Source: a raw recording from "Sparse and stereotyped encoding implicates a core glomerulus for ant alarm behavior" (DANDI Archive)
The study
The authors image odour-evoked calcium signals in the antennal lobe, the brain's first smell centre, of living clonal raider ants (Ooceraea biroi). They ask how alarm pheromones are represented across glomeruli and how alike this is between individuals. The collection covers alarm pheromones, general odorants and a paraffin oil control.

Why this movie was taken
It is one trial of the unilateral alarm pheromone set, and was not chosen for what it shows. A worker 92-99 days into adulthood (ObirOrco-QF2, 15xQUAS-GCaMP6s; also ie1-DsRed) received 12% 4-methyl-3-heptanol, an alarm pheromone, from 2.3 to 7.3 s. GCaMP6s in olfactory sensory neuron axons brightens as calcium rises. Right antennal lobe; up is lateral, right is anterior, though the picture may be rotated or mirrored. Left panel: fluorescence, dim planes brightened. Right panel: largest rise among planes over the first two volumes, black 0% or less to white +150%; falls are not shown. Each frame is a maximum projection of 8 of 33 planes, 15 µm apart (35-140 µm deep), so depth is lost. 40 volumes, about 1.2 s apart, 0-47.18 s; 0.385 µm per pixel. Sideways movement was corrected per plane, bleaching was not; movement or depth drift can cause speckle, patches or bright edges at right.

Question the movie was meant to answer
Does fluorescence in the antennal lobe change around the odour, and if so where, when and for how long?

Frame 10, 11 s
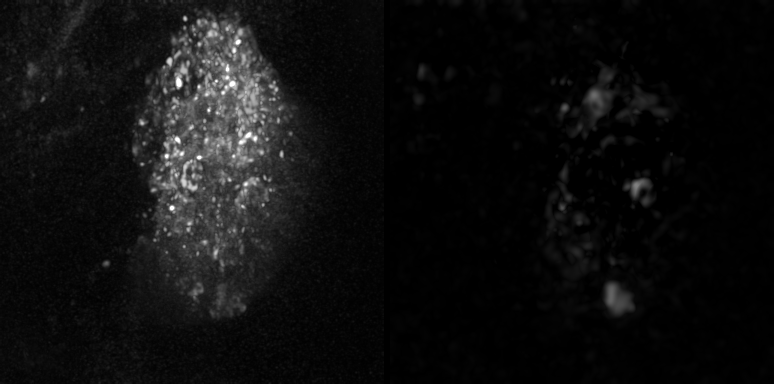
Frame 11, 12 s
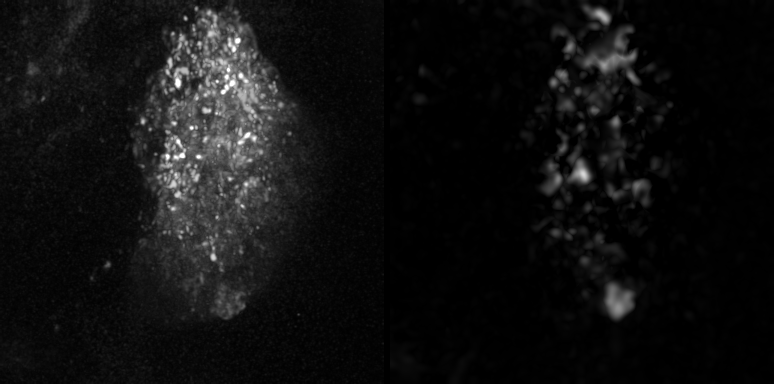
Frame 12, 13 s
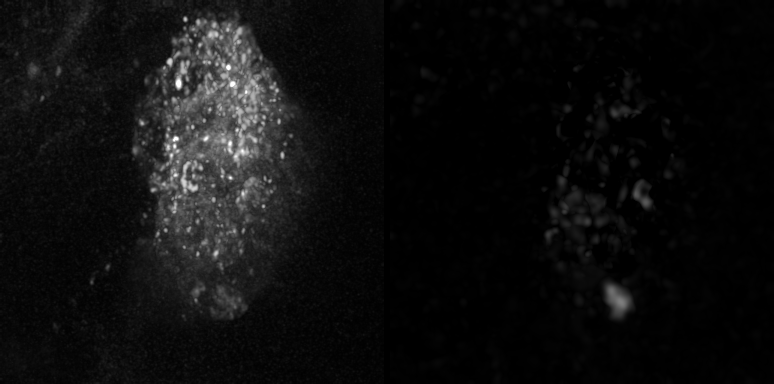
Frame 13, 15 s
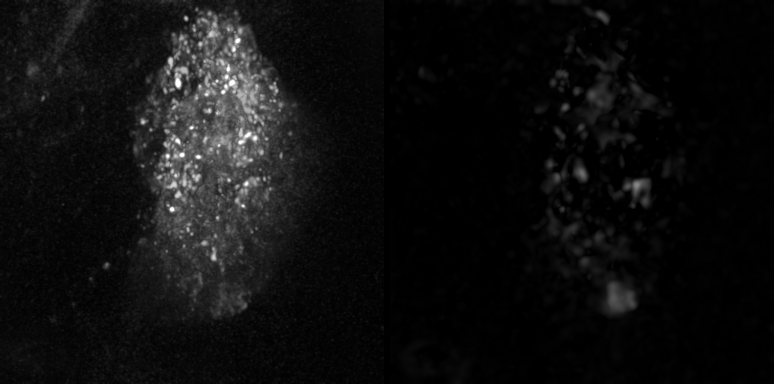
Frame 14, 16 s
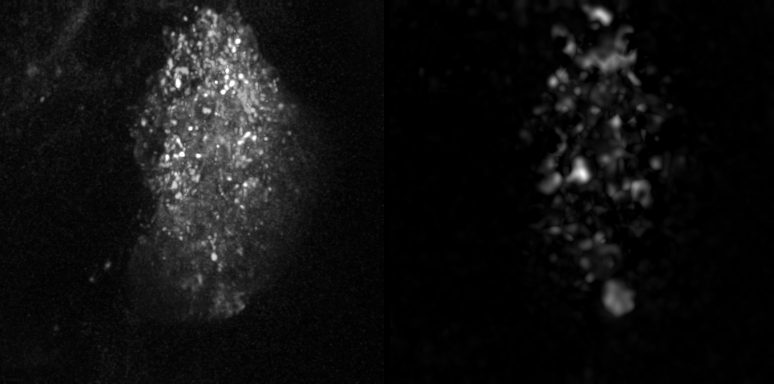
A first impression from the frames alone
The three candidate responses have nested windows: first on is last off. Seen: the medial-tip axons rise by 8 s and leave a tail that returns until about 45 s. The anterior arch appears at 11 s and fades by about 36-39 s. The bar lateral of mid-lobe appears at 17 s and is mostly gone by about 30-31 s. So each later site starts after and ends before the earlier one, and the tip is strongest near the centre of the windows (17-18 s). The notes time each site separately and do not compare the order. Inference: if odour at the antenna climbs slowly and then decays, receptor neurons of different sensitivity would be recruited in order and drop out in reverse order. On that view one trial would contain a rough concentration series. Alternatives are differing receptor kinetics, stronger signals simply staying above visible threshold longer, slow depth drift, or the bar not being a response. One trial, three sites.

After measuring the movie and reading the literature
Staggered starts seen, reverse-order endings mostly not
In one ant smelling an alarm pheromone, three spots in its first smell centre brightened one after another over about 7 seconds, but they did not reliably fade in reverse order, so this single trial does not show a hidden concentration series.

What decides the idea could not be tested here: the same ant's repeats, lower doses, a paraffin oil trial, registered raw planes, or odour measured at the antenna. Everything below is one trial and three sites picked by eye.

The first reader saw three sites in the antennal lobe start one after another and end in reverse order, and proposed that sensory neurons of different sensitivity join and leave as odour climbs and falls.

The reversed ending does not hold up. Full nesting appears in 13 of 144 ways of measuring the traces; the arch is usually last (74%), the tip rarely (10%). One cut does give the reader's order: the uncorrected trace at 25% of peak, with ends at 36.3, 35.1 and 30.2 s. That depends on a tip tail which jumps between near 0 and 18% in neighbouring volumes, too erratic for GCaMP6s decay (established knowledge) and expected of depth flicker (inference).

The staggered start is there: tip 8.5, arch 10.9, bar about 15.7 s, in this order in 136 of 144 choices. It survives comparison of volumes in like position. The bar was higher late in 7 of 7 pairs matched on the tissue around it, and went from 7% to 51% between two volumes that are alike.

The bar is still the weak point. Of 461 other lobe patches that brighten, 27% start as late, though only 2% also last to 27 s, and the fluorescence panel is almost flat there. The right panel is the largest rise among 8 of 33 planes, clipped at zero, with a two-volume baseline; that projection could turn a depth shift in one plane into a late bar, and with bleaching it shortens weak signals most. I put movement at about 25%.

An odour ramp also fits poorly in time, since the bar starts about 8 s after the odour stops. The cause of the stagger is untested: slow receptors, late odour, antennal movement and residual tissue movement all remain.

In four other ants with timeable sites, starts among hand-picked sites spread 1.2-3.7 s, against 7.2 s here. Three of them lean towards nesting (tau -0.71 to -0.84, few sites, ties), and weak late sites I left out exist. Odours or doses differ, so these are not repeats.

The source paper could not be opened. The nearest opened paper shows unequal glomerular timing in another ant; the longer spread is all that is left as new.

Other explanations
1. Receptors of different sensitivity recruited and dropped by a rising and falling odour (first reader), about 10%. For: start order; tau -0.71 to -0.84 in three other movies; nested order at a 25% cut of the raw trace. Against: nested in 13 of 144; the odour ends at 7.3 s (caption), yet the bar starts about 8 s later, so odour would have to keep rising after the valve closed; no antennal odour measurement.
2. Bar start produced by depth movement or tissue shift, about 25%. For: 27% of non-site patches start as late; flicker alone explains 0.37 of the bar's variance; flat fluorescence panel. Against: 7 of 7 locally matched pairs; only 2% of patches start late and last to 27 s. A shift in one plane that the 8-plane projection hides cannot be excluded.
3. One common time course, with start set by amplitude only, about 7%. For: offsets close together. Against: half-of-own-peak starts still differ, 8.5, 10.9 and 15.7-16.9 s.
4. Activity at the bar unrelated to the odour, about 3%. Only two volumes precede the odour, so untested.

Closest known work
PMC2841603 (opened in passages), nearest: in the ant Camponotus fellah, glomeruli differ in time to peak, some peaking after the odour ends, with slow return over seconds. Same: unequal timing across glomeruli. Differs: projection neurons, 1 s odour, spread of hundreds of ms to seconds, no nesting. Left as new: only a longer spread (about 7 s) in sensory axons, in one trial.
PMC11265976 (opened): same species, sensor and method; mean time courses, no start/end ordering.
PMC3474990 (opened in passages): honeybee glomeruli recruited as concentration rises; separate concentrations, not time within one trial.
PMC4712294 (opened in passages): moth projection neurons; mean latency did not fall with concentration and glomerular activation did not grow until undiluted odour.
PMC5186757 (abstract opening only, not opened): cockroach receptor neurons under odour ramps, the direct kind of test.

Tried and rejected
Motion regression on two texture components kept the start order (8.5, 10.9, 16.9 s) but gave half-maximum ends of 20.6 (tip), 30.2 (arch) and 29.0 s (bar); the tip value hangs on a flickering trace and is not relied on. Bleach correction of clipped dF/F left a raised late floor and was re-zeroed before timing. Peaks such as (580,172) and (601,15) follow lobe-wide flicker (r 0.86, 0.78) and were excluded. A shared second surge at 16-18 s was proposed and dropped. The left panel cannot time the bar. As a positive control, hand-picked sites in other2, other4 and other5 gave starts at 4.8-9.7 s.

